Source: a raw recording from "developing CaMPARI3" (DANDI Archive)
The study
CaMPARI is a fluorescent calcium sensor that violet light converts permanently from green to red while calcium is high. Its fluorescence also dims reversibly on binding calcium, the opposite sign to GCaMP. The authors expressed CaMPARI1 and candidate variants in mice with viral vectors and compared them by two-photon imaging of visual cortex.

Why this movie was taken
It is one of many recordings for that comparison, not chosen for what it shows. Mouse AAV CaMPARI 1 C5 (P60, sex unknown) received a local AAV injection of CaMPARI1. Primary visual cortex, 120 µm deep by the recording's name; 950 nm excitation. Left: fluorescence; active neurons should darken. Right: same area, fall below each pixel's 85th percentile in this clip, in noise units, 1 (black) to 21 (white). Clip 0 to 39.73 s, 150 frames about 0.27 s apart, each averaging 8 raw frames (4091-5290 of 9640), smoothed over 0.40 s, so fast events are blurred. Central 492x492 of 512x512 px; scale not recorded; may be rotated or mirrored. The excerpt was placed using the authors' traces, so it is not random. No motion or bleaching correction; mottle is noise, and movement, bleaching, stray light or vessel shadows can show. Stimuli, and whether photoconversion came before, are not stated.

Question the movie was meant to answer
Does CaMPARI1 fluorescence change over time in this field, and if so where, when and for how long?

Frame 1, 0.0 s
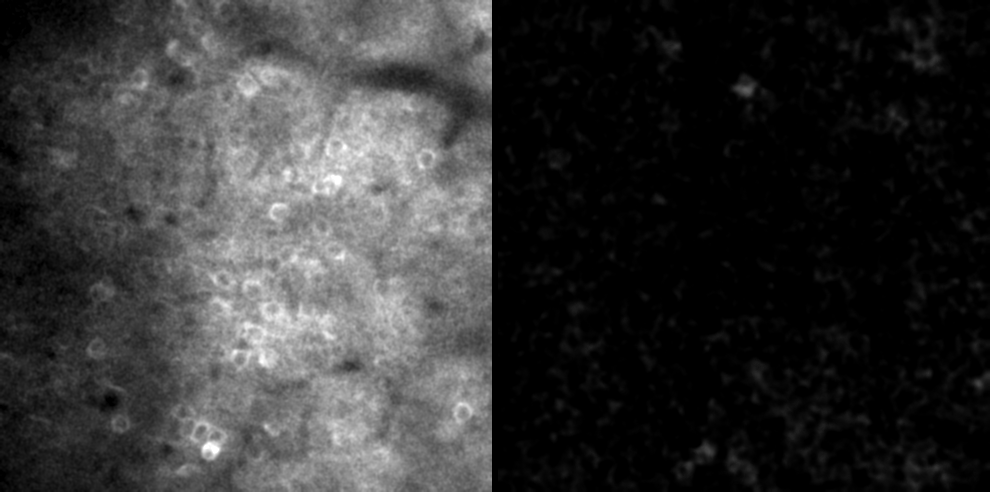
These are neurons of upper mouse visual cortex, probably layer 2/3 at this depth, making CaMPARI1 from a virus. Many somata appear as rings because the sensor fills the cytoplasm and is largely kept out of the nucleus; the hazy glow between them probably comes from labelled dendrites and axons. A dark, branching band near the top is probably a blood vessel, which holds no sensor and shadows tissue beneath it. One very bright cell in the lower cluster looks almost filled, with only a small, off-centre dark spot, probably because the focal plane grazes the edge of its nucleus.

When a neuron fires, voltage-gated channels admit calcium, which binds the sensor's calmodulin and dims its fluorescence until pumps and exchangers clear it. Activity should therefore darken a soma reversibly, and the recording asks which cells do so and for how long.

Most of the population is near its own bright baseline, so little calcium elevation is detectable. The exception is a bright soma beside the vessel, where a compact, cell-sized patch in the map shows a modest fall. Calcium may already be raised there, although one frame cannot exclude movement. The fainter signal at the lower cluster and along the field's edges is too weak to call activity.

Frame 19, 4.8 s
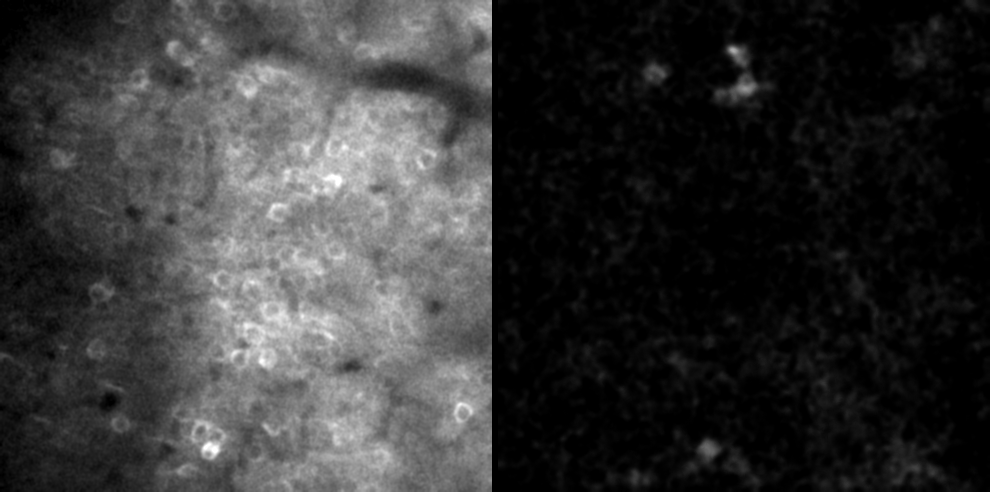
The soma beside the vessel first returns to its bright baseline: its initial deficit, about 9% relative to surrounding tissue, shrinks over 2 s and is gone by about 3.2 s. That would fit pumps and exchangers clearing calcium after activity that began before the clip. The weaker deficit at the filled cell in the lower cluster fades over much the same period, so it was more than momentary flicker.

From about 4.0 s both sites darken again, joined by a compact, ring-shaped patch to the left of the vessel-side soma and another by the vessel's margin, which lead by about 0.3 s. By 4.8 s the vessel-side soma is about 10% and the filled cell about 6% below their surroundings. The whole field also dims by nearly 4% from its brightest moment near 2 s. A synchronous burst could raise calcium in scattered neurons and their processes together. The field-wide part could instead come from blood, because GFP that does not sense calcium also changes brightness in mouse cortex as vessels dilate (PMC12119086). The tissue stays in register and the resting rings keep their clarity within noise, so brain movement is an unlikely cause of the compact falls.

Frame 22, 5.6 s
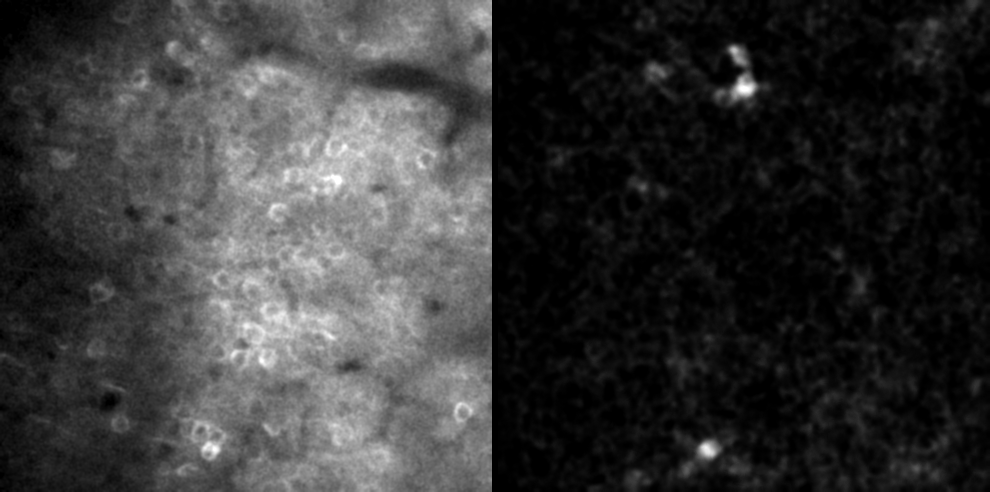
The two main somata now pull away from the other sites. The filled cell in the lower cluster darkens steadily for about 0.8 s, to about 10% below its surroundings, and the soma beside the vessel deepens from about 10% to 17%, its bright ring sinking toward the neuropil. If this is calcium, entry is still outpacing clearance, as a train of spikes would produce; the sensor's slow response could also stretch a brief burst into such a ramp.

The patch to the left of the vessel has nearly levelled off at about 10%. Neighbouring rings in the lower cluster keep their position, outline and brightness relative to surrounding tissue while the filled cell dims, so calcium in that cell gains support over movement. The vessel-side soma is less secure, because the adjoining vessel margin, which need not contain a neuron, stays dark and changes little beyond its own fall of about 14%. A local change at the vessel could contribute there. Weaker falls of about 5-8% appear at a soma toward the left edge, at another between it and mid-field, and at two sites by the lower border. Neither main soma has begun to recover.

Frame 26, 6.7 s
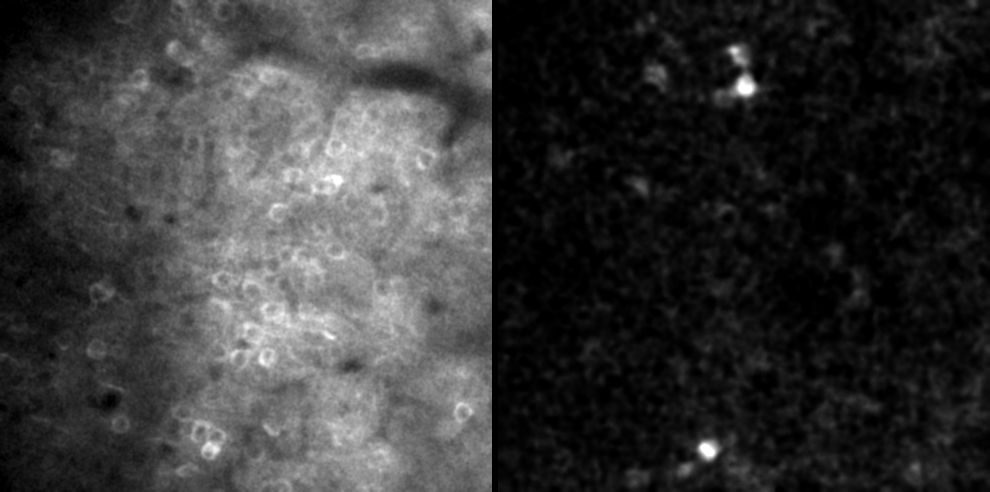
The same two neurons stay dim, so neither has started to recover about 2 s after the fall began, but the decline is slowing. The vessel-side soma levels off near 19% below its surroundings from about 6.1 s and the filled cell near 12%. If this is calcium, continued spiking probably now balances clearance; slow calcium release from the sensor could also prolong the fall.

The vessel-side soma separates from the vessel margin: its deficit contracts into a compact, soma-sized patch while the strip joining them fades and the margin's own deficit merely holds, at about 14%. This makes a shared vessel effect less convincing for that soma, though not excluded. Movement is also unlikely, because the tissue stays in register.

The patch to the left of the vessel holds, and the somata toward the left edge deepen to 7-9%. The whole field is now about 5% dimmer than at its brightest, in nearly the same proportion over bright and dark tissue, with no spreading wave. Shared neuropil calcium could do this, but so could more blood absorbing light. Any strong activity is confined to a few cells.

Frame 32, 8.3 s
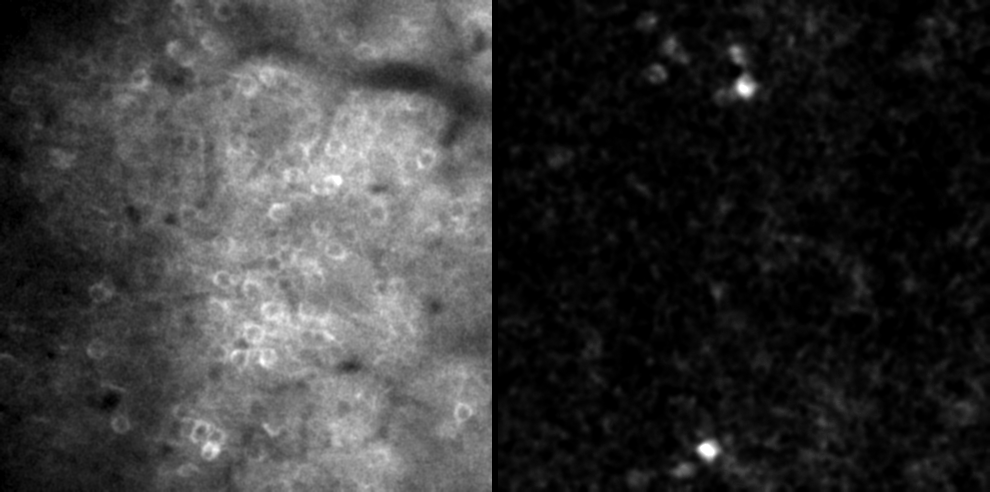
The two most active candidates begin to part. The filled cell in the lower cluster holds its fall of about 12%, now more than 3 s after onset, while the soma beside the vessel eases from about 19% to 17% by 8.3 s. If this is calcium, entry still roughly balances clearance in the first cell, whereas pumps and exchangers may be starting to win in the second. The vessel margin recovers earlier than its neighbouring soma, further weakening a single shared cause.

To the left of the vessel, two more somata join the ring-shaped patch, each reaching about 8% by 8.0 s, while that patch eases slightly to a similar depth. A ring fits dimming of cytoplasmic sensor around a largely unlabelled nucleus, so modest calcium rises are possible. These falls exceed the field-wide dimming, and the resting rings keep their place and sharpness within noise, so a depth shift is not needed to explain them. A bright soma toward the left edge and two sites by the lower border stay 7-9% down. The neuropil shows only faint, shifting mottle over its even fall, without a coherent wave.

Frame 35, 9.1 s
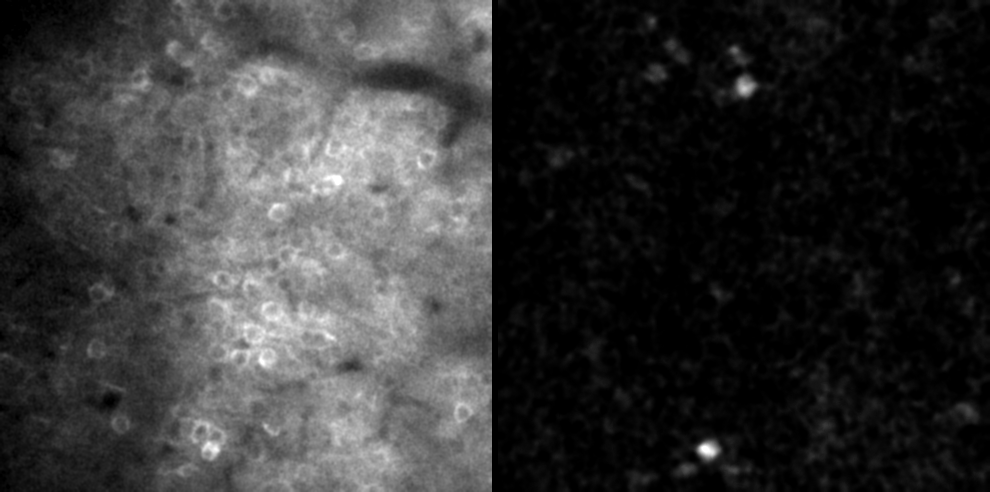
Recovery now dominates the field, but its pace differs between neurons. In the soma beside the vessel, the deficit shrinks steadily from about 17% at 8.3 s to 14% at 9.1 s, so the easing noted earlier was the start of a real decline. If this is calcium, spiking has probably slowed or stopped, and pumps and exchangers now outpace entry. The filled cell stays about 12% down, more than 4 s after onset. It may still be firing, or it may have taken in more calcium and need longer to clear it; the near-saturated map could also hide a small early recovery.

The small group to the left of the vessel eases only slightly, while the whole field brightens by about 1%. That shared return fits either neuropil calcium clearing or blood volume settling. The lower cell's persistence, by contrast, favours a cell-specific signal. One neuron moves the other way: an isolated ring-shaped soma near the right edge dims weakly, by about 5-6% at 8.8 s, which may be a small calcium rise.

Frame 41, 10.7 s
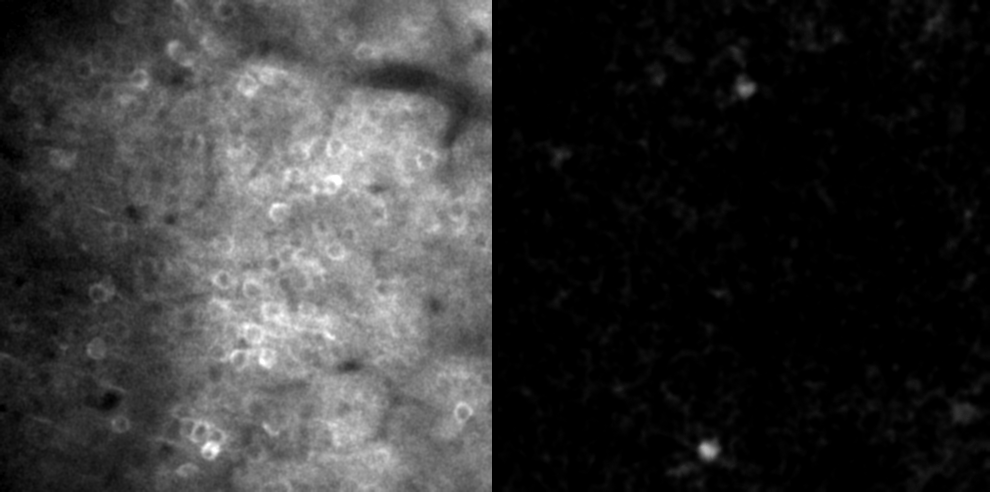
The filled neuron in the lower cluster now starts to recover: its deficit shrinks from about 12% to 9% after 9.6-9.9 s, while its soma brightens again. If this is calcium, firing has probably slowed and pumps and exchangers now outpace entry, though slow calcium release from the sensor could set part of the pace. The soma beside the vessel pauses near 15% until about 9.9 s, then resumes, reaching about 12% by 10.7 s. Sparse renewed firing could explain that pause. Neither neuron reaches baseline, about 6 s after onset, so these are prolonged signals that are only partly reversed so far.

The broad fall clears across most of the field. The group to the left of the vessel splits: its uppermost soma is almost back, while the other two keep about half of their deficits. The bright soma toward the left edge instead reaches its deepest fall, about 9%, near 9.6-9.9 s. The isolated ring near the right edge eases, then dims again to about 6% by 10.4 s. These differing courses suit separate small calcium rises better than one shared return.

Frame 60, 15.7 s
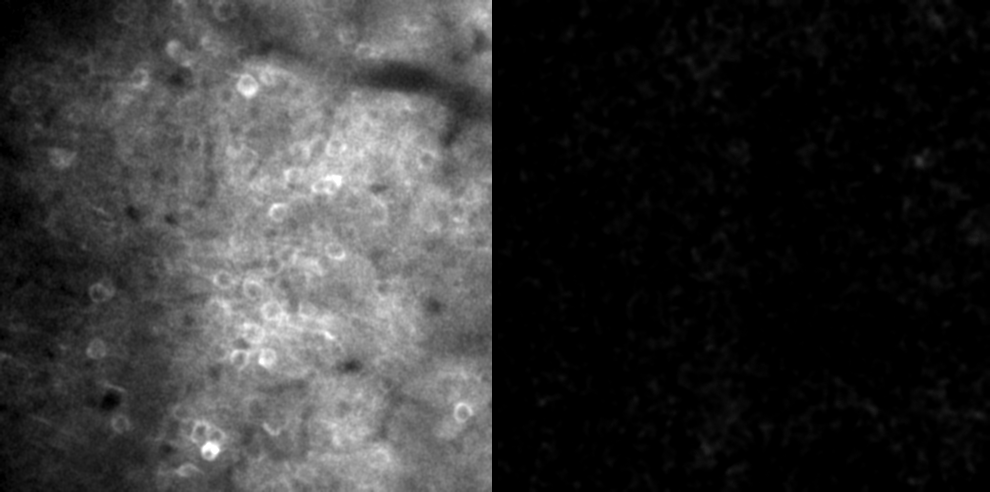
Both leading neurons complete their return to baseline, at nearly the same time but by different routes. The vessel-side soma falls to about 7% at 11.5 s and 5% at 12.3 s, keeps a residue of 3-4% until about 14.7 s, and is level by 15.2 s. The filled cell stalls at about 7-8% between 11.2 and 13.1 s, then recovers to 3% at 14.1 s and to nothing distinct by 15.7 s. Both dimmed for about 11 s. If this is calcium, clearance has restored resting levels, with a little renewed firing perhaps causing the stall. Slow release from the sensor probably lengthens the tail: purified CaMPARI1 lets go of calcium at about 0.29 per second, a time constant near 3.4 s (PMC6202339), although release may be faster at body temperature.

The left-edge soma holds about 7% until near 12 s, then recovers by 15 s, and the right-edge ring is level by about 13.6 s. From 13.6 s a ring-shaped soma below the vessel's right end dims by about 5% while the field is otherwise bright. A small calcium rise there is possible, but it is too weak to be sure.

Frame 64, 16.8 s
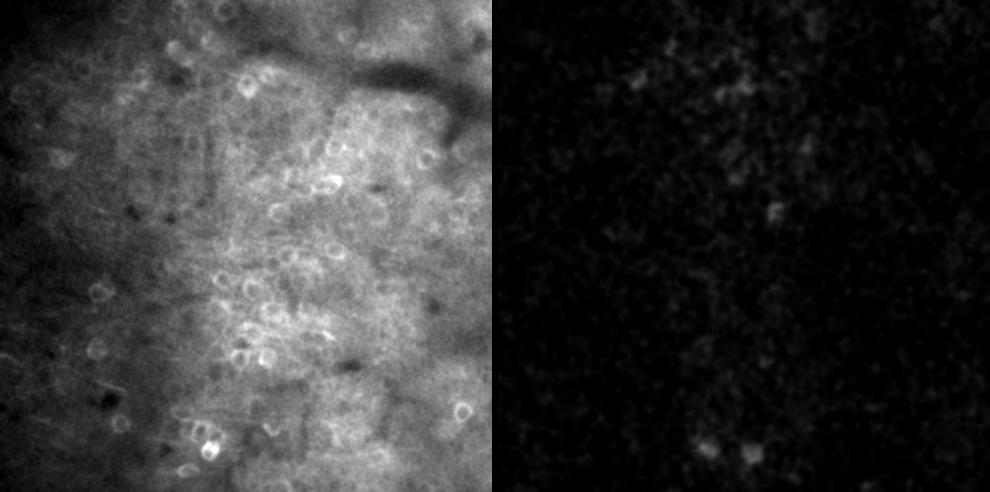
A second episode begins only about half a second after the last one cleared, and for the filled neuron it is a weaker one. That cell dims by only about 4% from 16.3 s, while a compact patch just to its right appears at 16.3-16.5 s and reaches about 10% by 16.8 s. No clear ring marks that patch, so it could be a faint or out-of-focus soma, or labelled processes. If this is calcium, a new burst has started to fill both, with entry outpacing clearance. The repeat in the filled cell, which keeps its outline, favours activity there.

A ring-shaped soma in mid-field also dims progressively, to about 7%, as do the vessel-side soma, to about 6%, and a ring to its left. The whole field falls by a further 1-2%. These somata fall beyond that shared change, so local calcium rises are plausible. The ring below the vessel's right end instead loses part of its faint deficit, so the cells do not all move together.

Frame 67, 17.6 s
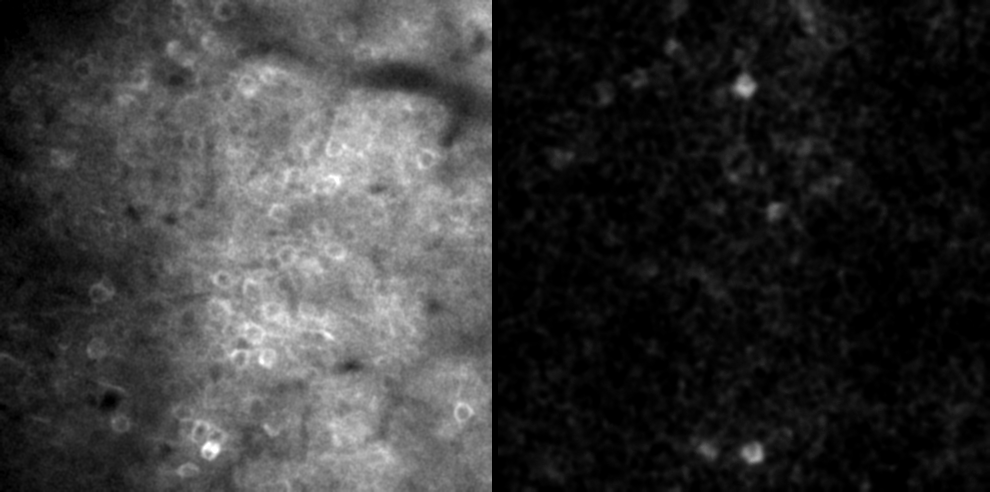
The soma beside the vessel now joins strongly in the second episode. Its deficit grows from about 6% at 16.8 s to 12% by 17.6 s, as its ring sinks toward the neuropil, and it gives the strongest signal on the map. If this is calcium, renewed firing is driving entry faster than clearance. A faint thread of dimming extends below it, possibly a dendrite, but barely above the mottle.

The patch to the right of the filled cell started about 0.3 s earlier and deepens to about 14%, in a compact, soma-sized spot, making a dim or out-of-focus neuron more likely. The filled cell itself stays at about 4%, so its second response is so far small compared with its first, and the two sites are not simply following one shared signal. The mid-field ring holds its modest dimming, near 7-8%.

The bright soma toward the left edge dims again, by about 7%, alongside the vessel-side soma. The resting rings keep their place, with clarity varying no more than noise, so a depth shift is not needed. The whole field is at a shallow trough, about 4% down.

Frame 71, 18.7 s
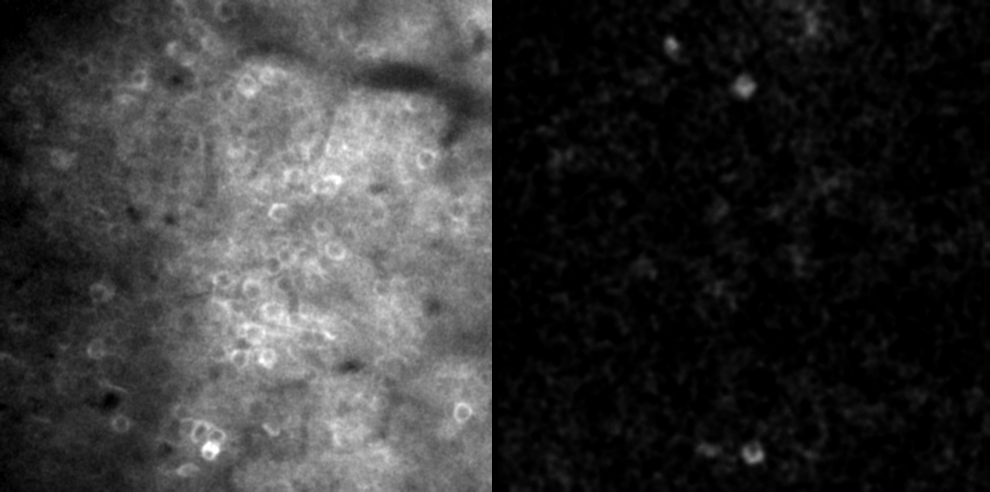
The second episode narrows to a few neurons. The soma beside the vessel holds its fall until about 17.9 s, then eases slightly to about 11%; the patch right of the filled cell weakens from about 14% to 12%. If this is calcium, pumps and exchangers are just beginning to outpace entry. That patch now shows a darker centre on the map, as expected for cytoplasmic sensor around a largely unlabelled nucleus, so a dim neuron looks likelier than tangled processes. The filled cell fades to a faint remnant.

A small soma up and to the left of the vessel-side cell does the opposite: its deficit strengthens steadily, from about 6% to 10%, while most other signals fade and the field as a whole brightens. A later, cell-specific calcium rise is the simplest reading.

The mid-field ring loses about half of its deficit as it brightens, and the left-edge soma keeps nearly all of its own, so cells again recover at separate rates. The suspected dendritic thread vanishes by 18.1 s and remains unconfirmed.

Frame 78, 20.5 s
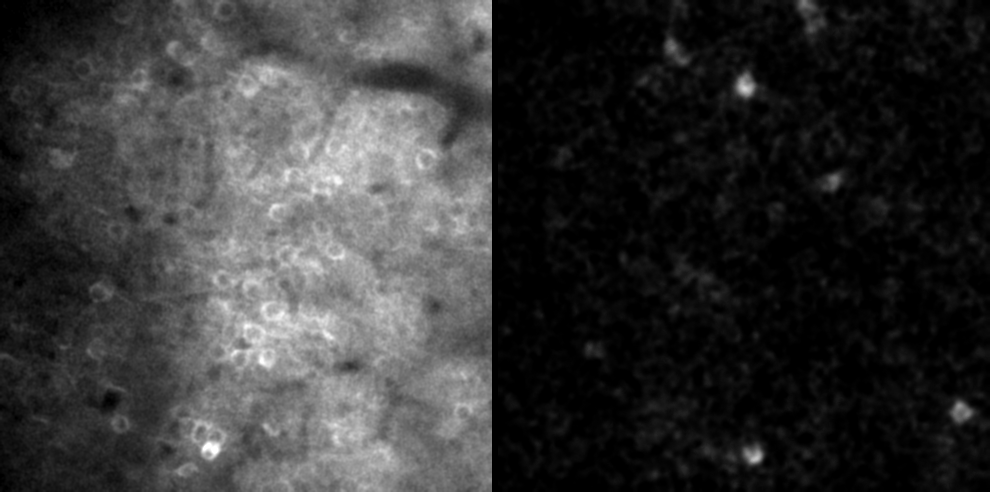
A new set of neurons joins while the filled cell in the lower cluster loses most of its second response. The isolated ring-shaped soma near the right edge, which showed only weak dimming before, falls abruptly: it is near baseline until 20.0 s, about 7% down at 20.3 s and still falling at 20.5 s, as its ring sinks toward the neuropil. If this is calcium, a burst has just begun, with entry far outpacing clearance. A bright soma in the upper middle of the field fades earlier, from about 19.2 s, to nearly 7% at 20.3 s.

The soma beside the vessel reverses its brief recovery and deepens from about 10% to 14% after 19.2 s, consistent with renewed firing. The neuron right of the filled cell deepens with it, from 12% to 15%, so the start of clearance suggested earlier has not carried through.

These staggered onsets favour separate cellular responses. The soma up and to the left of the vessel-side cell weakens to about 6% near 19.7 s and then dims again, on a course of its own that calcium could produce.

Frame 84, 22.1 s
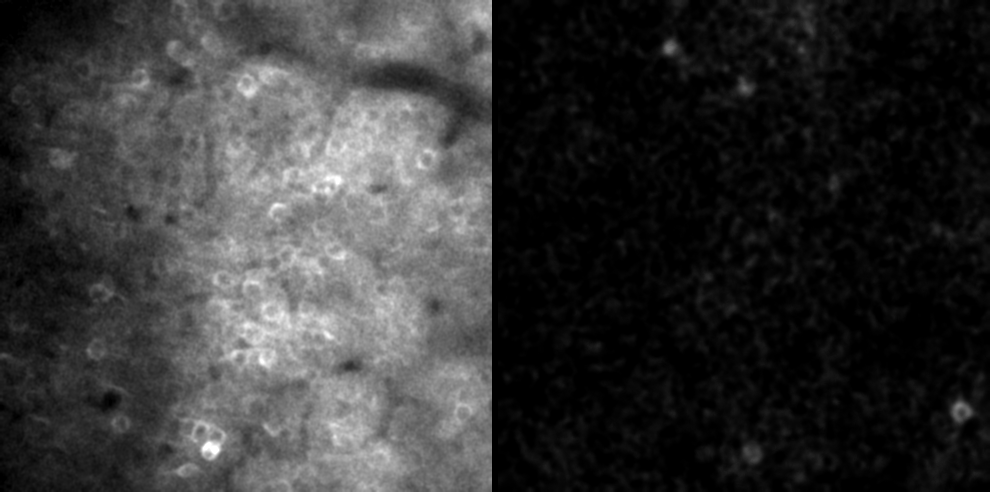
Most of the active set now turns toward recovery, in sequence. The bright upper-middle soma goes first, with little deficit left by 21.3 s. The vessel-side soma eases steadily from about 14% at 20.5 s to 7% by 22.1 s, and the neuron right of the filled cell follows almost exactly the same course, so each still holds about half its peak. If this is calcium, firing has slowed and pumps and exchangers are winning.

The neuron near the right edge, the latest to start, deepens to about 16% at 21.1-21.3 s, when its ring nearly vanishes into the neuropil, then eases but remains the strongest signal. Its deficit is itself a ring, matching cytoplasmic sensor around a nucleus, which supports a calcium rise in that cell.

The vessel-side soma is clearing faster than in the first episode, when its recovery took several seconds. A smaller calcium load, or firing that stops more cleanly, could explain this. The soma up and to the left of it does not join the recovery: it reaches its deepest fall, about 11%, at 21.3-21.9 s in a compact patch, which suits a separate calcium response.

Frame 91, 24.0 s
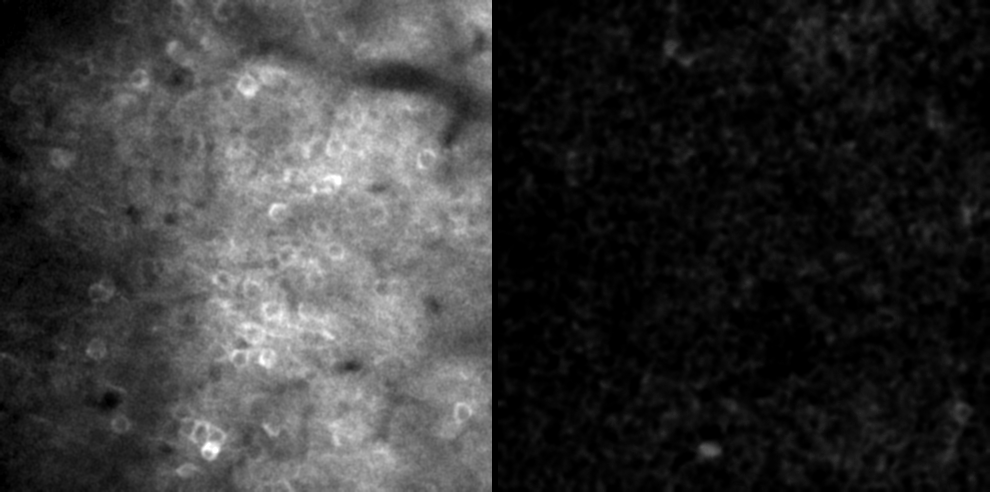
The second wave of activity winds down while the filled neuron in the lower cluster dims a third time. The right-edge neuron recovers steadily: its ring-shaped deficit weakens to about 5% by 24.0 s, about 3.5 s after its abrupt fall, as the ring itself returns. If this is calcium, pumps and exchangers are restoring its resting level. The vessel-side soma is almost level by about 22.9 s and the neuron right of the filled cell by about 23.5 s.

The filled cell shows little deficit until 22.9 s, then a compact patch appears and reaches about 5% by 23.5-24.0 s while its neighbours stay quiet. A new, cell-specific burst is the likeliest reading. Its cap and its small dark interior dim in nearly the same proportion, and adjacent rings keep their brightness, so a shift of focus onto the nucleus would not explain it well.

The whole field falls by about 1% over the same second, too diffuse to call activity. A narrow patch at the far right margin begins to dim within it.

